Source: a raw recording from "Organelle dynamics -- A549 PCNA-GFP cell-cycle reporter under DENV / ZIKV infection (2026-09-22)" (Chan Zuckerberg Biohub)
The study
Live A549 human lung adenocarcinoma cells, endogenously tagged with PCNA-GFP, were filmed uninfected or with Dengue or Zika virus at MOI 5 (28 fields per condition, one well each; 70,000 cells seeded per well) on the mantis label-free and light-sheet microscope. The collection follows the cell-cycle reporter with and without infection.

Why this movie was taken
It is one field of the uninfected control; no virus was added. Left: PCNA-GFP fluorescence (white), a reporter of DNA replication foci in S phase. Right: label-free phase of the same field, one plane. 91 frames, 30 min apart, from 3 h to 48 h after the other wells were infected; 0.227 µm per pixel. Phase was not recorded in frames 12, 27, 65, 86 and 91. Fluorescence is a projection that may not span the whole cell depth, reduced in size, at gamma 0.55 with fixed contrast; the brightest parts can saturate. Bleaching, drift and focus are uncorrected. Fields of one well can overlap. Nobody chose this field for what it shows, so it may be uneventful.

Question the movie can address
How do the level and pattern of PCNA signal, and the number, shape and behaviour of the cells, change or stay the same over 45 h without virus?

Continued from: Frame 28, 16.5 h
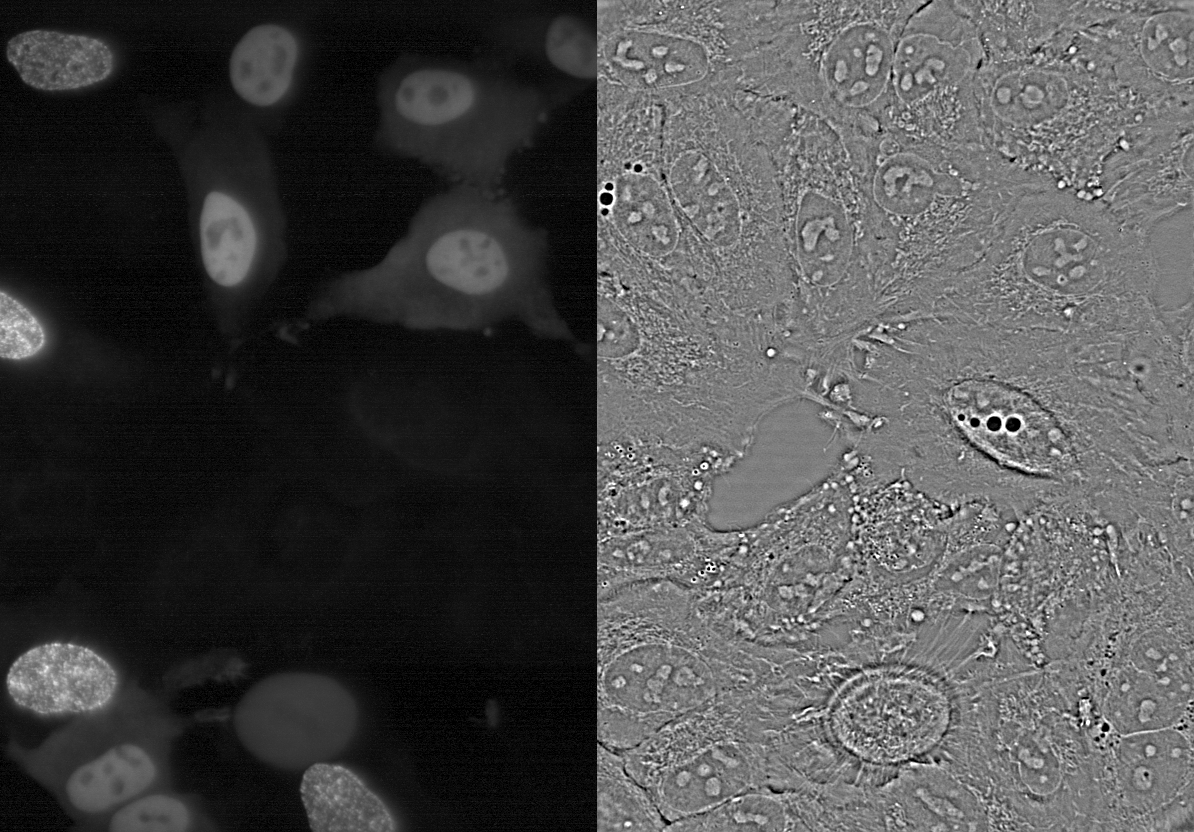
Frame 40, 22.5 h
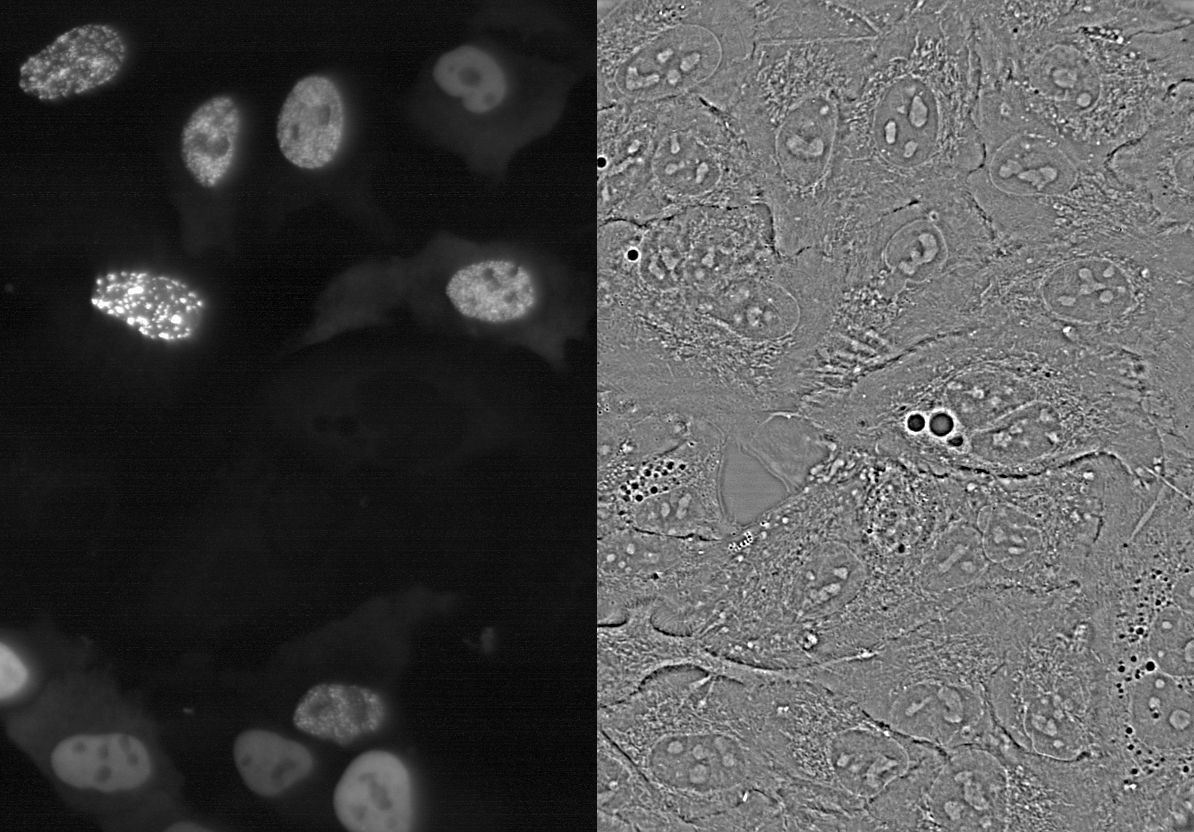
The G1 cells above the gap now begin replicating, one by one. The uppermost nucleus gains PCNA foci at 17.5 h, the right neighbour at 19.0 h, and the left, motile cell only at 22.0 h. The first and last are sisters from the division at 9.0 h, so one spent about 8.5 h in G1 and the other about 13 h.

The mitotic cell had divided by 17.0 h. Its upper daughter shows foci at 22.5 h, a G1 of about 5.5 h, while its sister remains smooth. The lower-left smooth nuclei, daughters of the 4.0 h division, still show no foci, so G1 length varies widely. Meanwhile, the S-phase cell from the left edge develops large late-S foci. The lower-left and bottom S-phase nuclei, replicating since 5.0 and 6.5 h, have lost theirs by about 20.5 and 22.0 h and enter G2, giving S phases of about 15 h.

A nearly PCNA-negative cell is rounded at 18.0–19.5 h and is two bodies at 20.0 h, so it divided; a second is round beside it at 19.0 h. The droplet-bearing lens loses its sharp outline. The right-hand bare patch closes and a thin lamella narrows the main gap.

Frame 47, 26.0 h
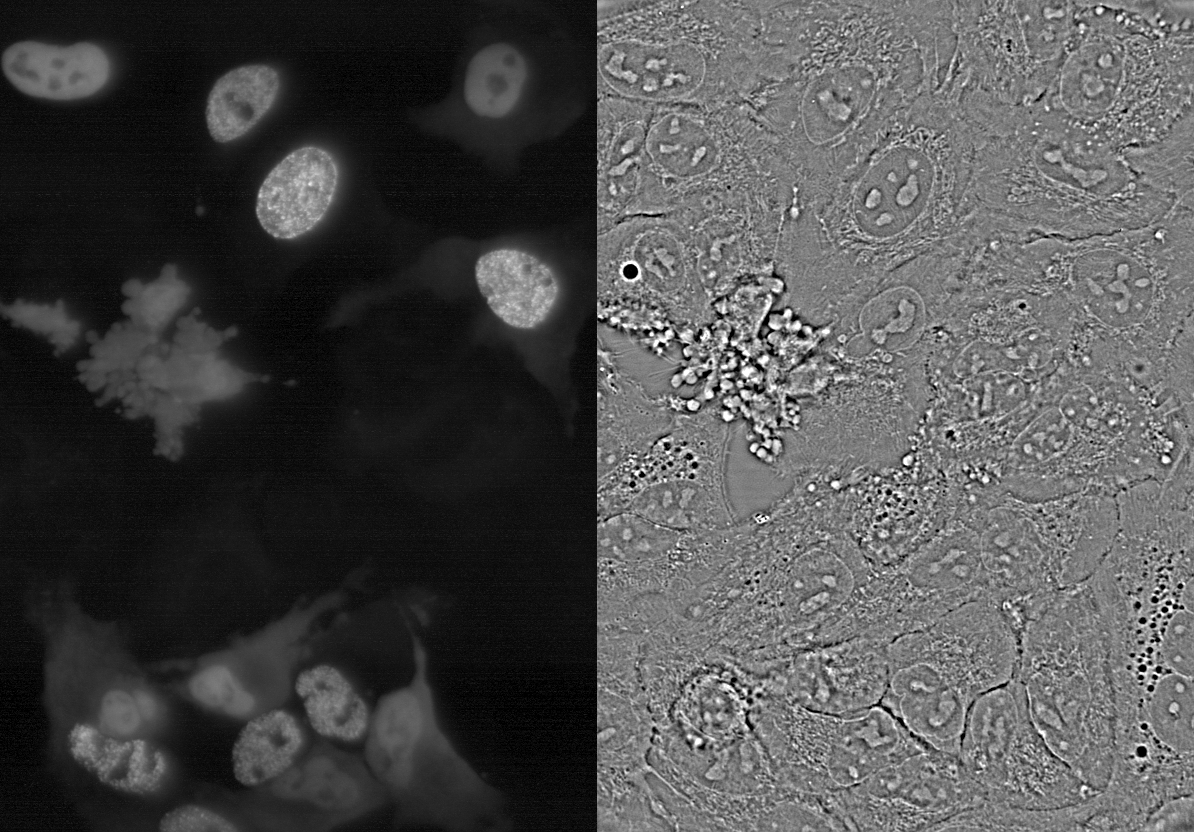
A wave of divisions runs through the field. The left-hand cell unloads nearly all its large late-S clamps within 30 minutes, spends about 2.5 h in G2, and is rounded at 25.5 h, with a dim bar of PCNA-excluding chromosomes that looks like a metaphase plate. By 26.0 h it is a mass of PCNA-filled blebs with a separate lobe at the edge. This is probably violent anaphase or cytokinesis blebbing, though death cannot yet be excluded. The droplet-bearing, nearly PCNA-negative cell sets the precedent: it was contracting at 23.0 h, rounded at 23.5 h, blebbed at 24.0 h and had flattened by 25.0 h, apparently as two daughters.

The left-edge and bottom G2 cells also divide by 25.0 h, spilling PCNA into spreading daughters.

Replication starts in the smooth sister by 23.5 h, after roughly 6 h of G1, and in the lower-left nucleus at 25.0 h; that nucleus can be followed back to its birth at 4.0 h, so its G1 lasted about 21 h. The top-left nucleus enters G2. The left-hand cell's rounding reopens bare substrate.

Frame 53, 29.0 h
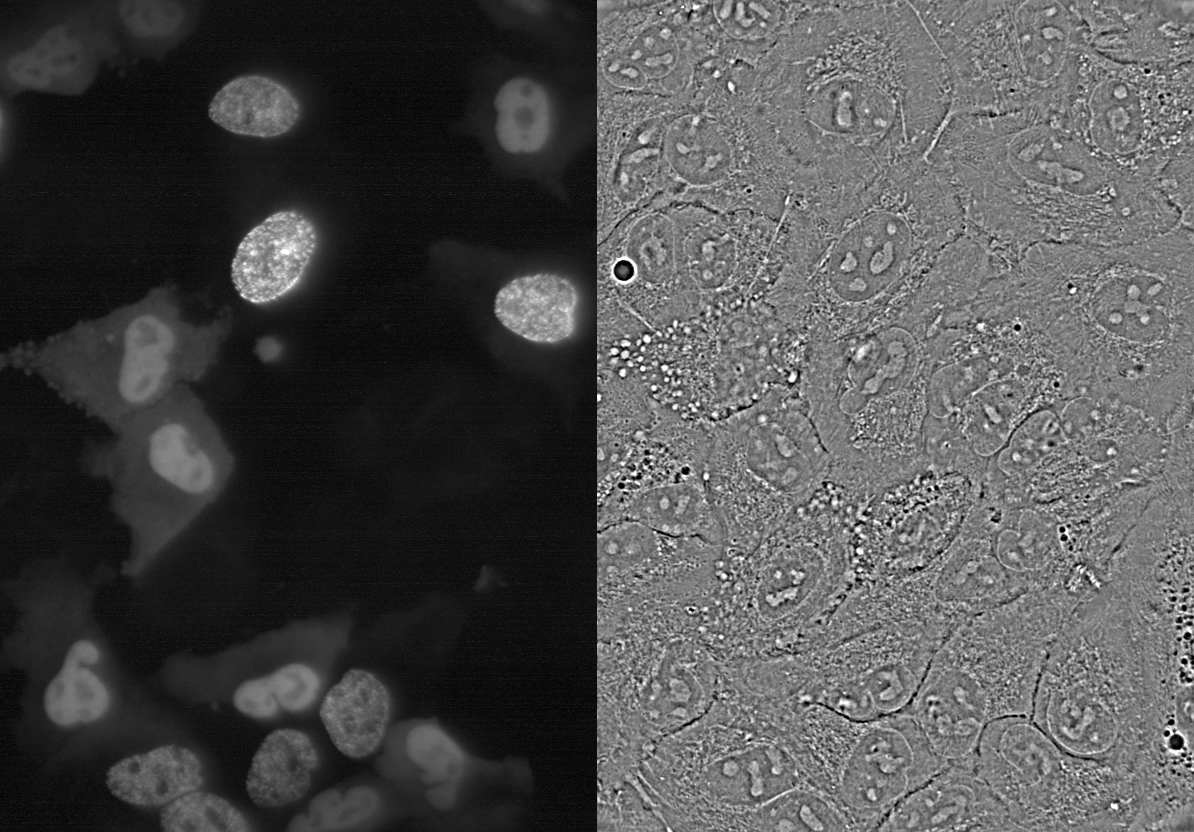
The blebbing left-hand cell survives: its blebs collapse within 30 minutes into a spreading mass with PCNA-bright nuclei, and by 27.0 h it is clearly two daughters, so the violent stage was division, not death. Their nuclei then grow brighter against the cytoplasm, consistent with PCNA re-import. Division shed several PCNA-containing cytoplasmic fragments. One persists, apparently on a nearly PCNA-negative neighbour; whether it is engulfed is unclear. As the daughters flatten, the substrate reopened by rounding is covered and the gap is essentially closed.

The top-left G2 cell rounds by 27.0 h with a dark band across its diffuse PCNA, probably its chromosome plate, blebs at 27.5 h and leaves two dim, spreading daughters.

Meanwhile the central nucleus, the one that began replicating at 17.5 h, gains brighter, coarser foci and rim spots, moving toward late S after some 11.5 h. Its mean nuclear PCNA has roughly tripled since then. The lower nuclei remain in S. Several early G1 nuclei are folded or lobed, including one lower-left daughter whose small separate-looking piece appears to join its main nucleus.

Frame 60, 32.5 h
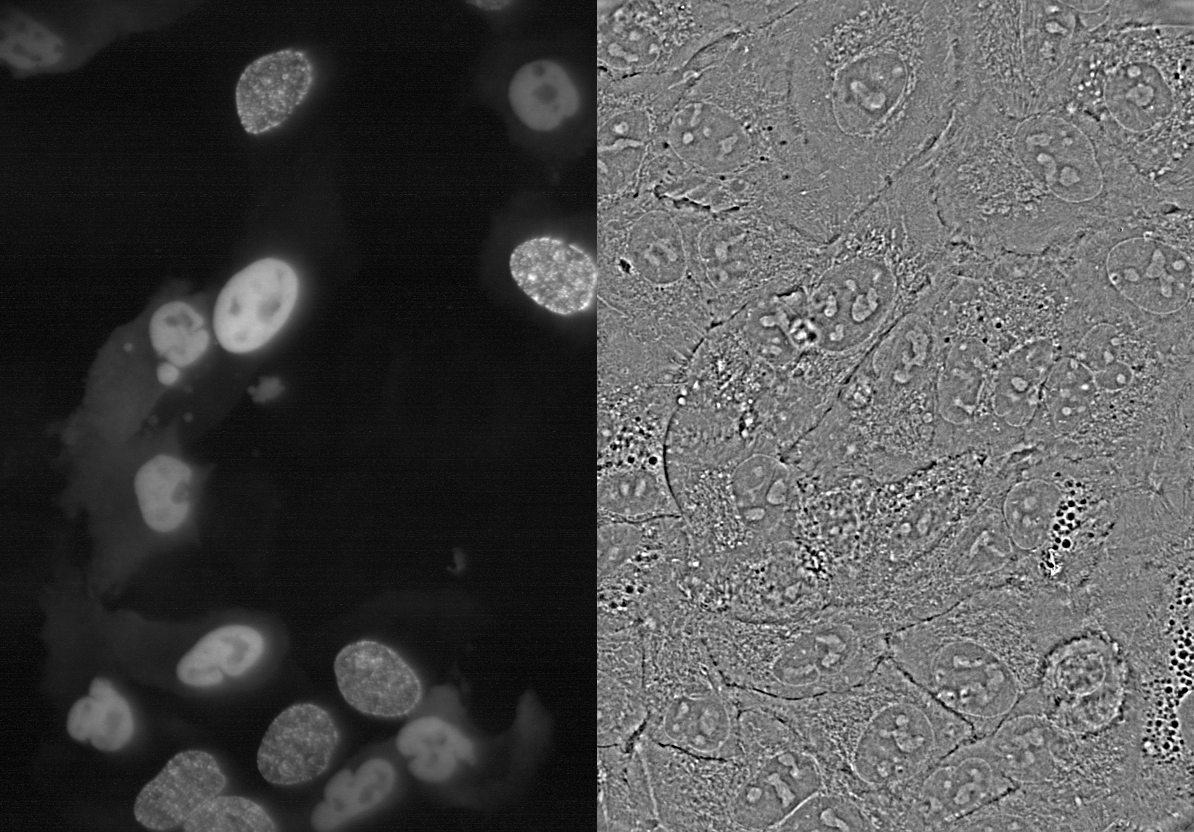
The central cell completes replication. Its PCNA foci gather into large, bright clumps by 30.0 h, shrink to scattered spots at 31.0 h and are gone by 31.5 h, leaving smooth PCNA that spares the nucleoli. S phase therefore lasted about 14 h, ending in rapid clamp unloading, and the cell is now in G2. The right-hand nucleus, replicating since 19.0 h, gains coarser foci and rim spots. The lower S-phase nuclei remain finely speckled.

Nearly PCNA-negative cells also keep dividing. One has rounded with a chromosome plate at 30.0 h and has flattened by 31.0 h. Its very faint fluorescent disc does not prove that it carries tagged PCNA: between divisions the weak signal of the clearest such cells lies mainly in the cytoplasm and spares the nucleus, as autofluorescence would. Another rounds by 31.5 h and is two blebbing bodies at 32.0 h. Only one compact body is obvious at 32.5 h, so whether its daughters overlap, one has flattened or cytokinesis failed is unclear.

The left-hand daughters still lack foci 6.5 h after birth. The upper one's elongated nucleus rounds up, leaving a small PCNA-filled body beside it, probably a pinched lobe or micronucleus.

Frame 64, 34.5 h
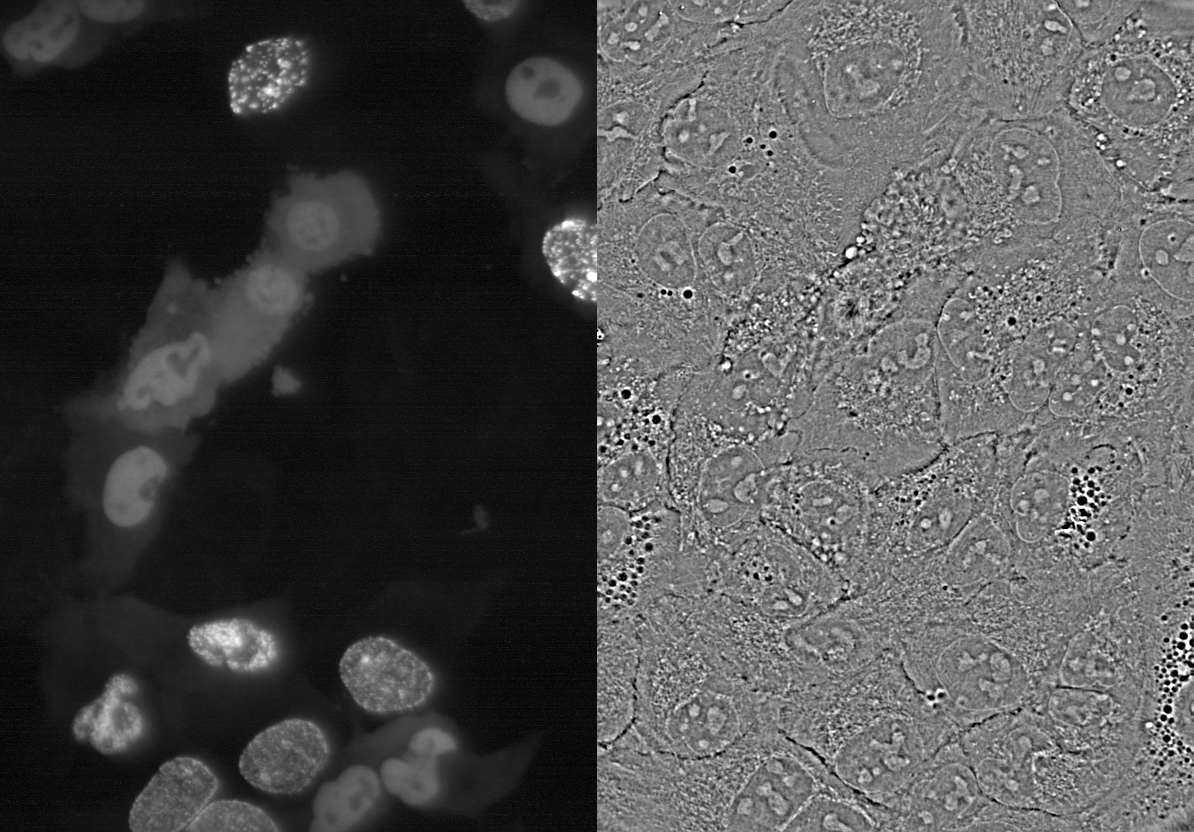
The central G2 cell divides. PCNA stays nuclear until 33.0 h and fills the whole cell by 33.5 h, so the envelope broke down about 2 h after its last foci, while the cell was still elongated rather than round. By 34.0 h it is short and blebbing, with two dark bands that are probably separating chromosome sets. At 34.5 h two joined daughters each have a faint PCNA-enriched nucleus, as expected from envelope re-formation and import.

Two lower-left G1 nuclei start replicating almost together, smooth at 33.5 h and with foci at 34.0 h. They are sisters, the daughters of the left-edge cell that divided at about 24.5 h, so both spent about 9.5 h in G1. The top and right-hand nuclei coarsen their foci toward late S.

The upper left-hand daughter still lacks foci 8.5 h after birth. Its nucleus folds as its neighbour divides, and the small body is no longer distinct, which favours a lobe over a micronucleus.

The blebbing, nearly PCNA-negative cell has flattened, and two nuclei now lie at its site, making failed cytokinesis less likely.

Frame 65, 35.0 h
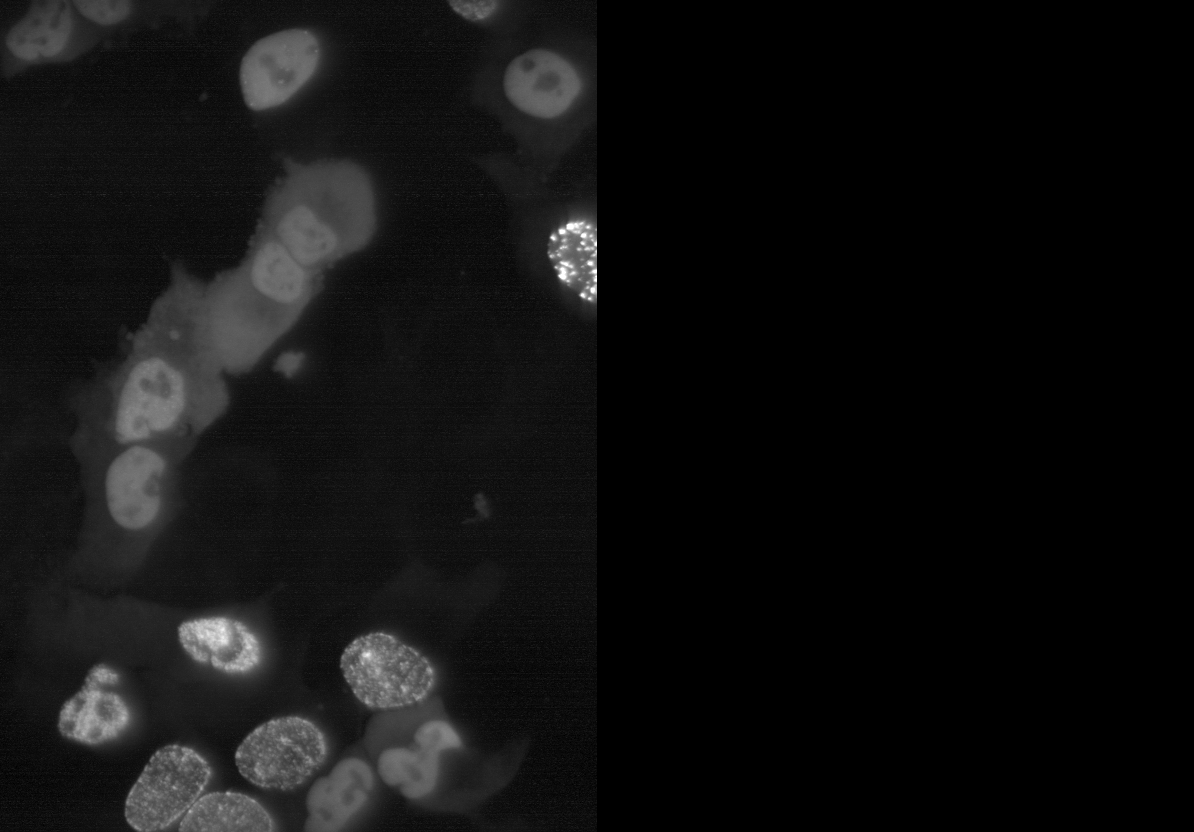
The top cell finishes S phase within this half hour. Its many coarse PCNA foci are gone apart from one or two faint specks, and the nucleus is smooth around its nucleoli, so nearly all remaining clamps have been unloaded and the cell is entering G2. The right-hand nucleus keeps large, bright foci and is still in late S, while the lower nuclei keep fine speckles and the two lower-left ones remain in early S.

The newborn central daughters are rebuilding their nuclei. PCNA now stands out more sharply against the cytoplasm, fitting continued import, and both nuclei have grown and moved toward each other until they almost touch. Nuclei often shift back toward the division site after telophase, but without phase I cannot exclude incomplete separation.

The upper left-hand daughter's nucleus unfolds into a compact oval with no separate body, further favouring a lobe over a micronucleus. It looks slightly grainy, but has no clear foci 9 h after birth.

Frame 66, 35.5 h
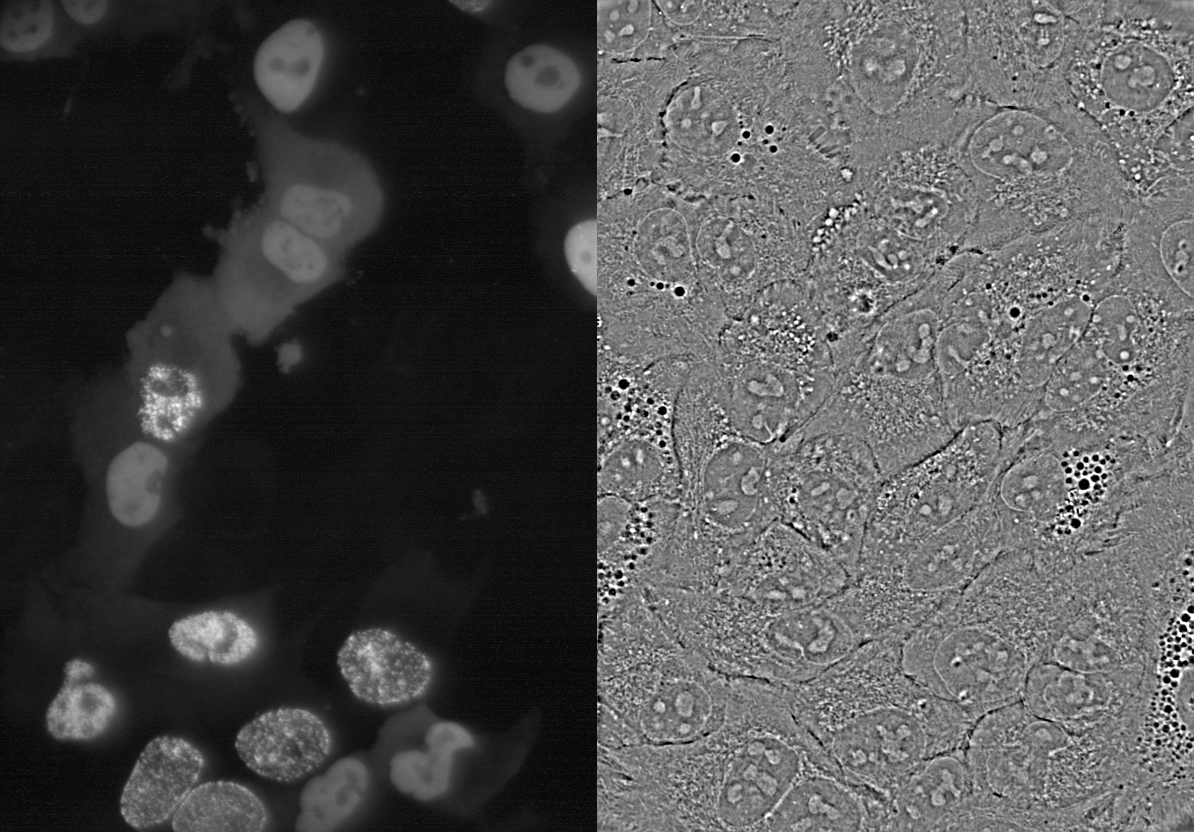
The upper left-hand daughter starts S phase about 9.5 h after birth. At 35.0 h its PCNA was smooth to slightly grainy; now it is concentrated in many bright foci around dark nucleoli, so large numbers of clamps have been loaded onto DNA within about 30 minutes. Its sister remains smooth, showing that even sisters sharing a birth time and neighbourhood can enter S separately.

The right-hand cell makes the opposite transition: its large late-S foci vanish, leaving bright, smooth nuclear PCNA, as expected when replication ends and the clamps unload. The top cell's last specks are also gone, placing it in G2. The lower nuclei keep replicating, with somewhat more distinct foci in the one farthest right.

The central daughters have separate nuclei, and phase shows irregular nucleoli in each, fitting early G1 rebuilding. I see no clear boundary between them, so complete cytokinesis remains unconfirmed. Phase also shows a nearly continuous sheet with no obvious gap, yet cells still enter S phase at this density.

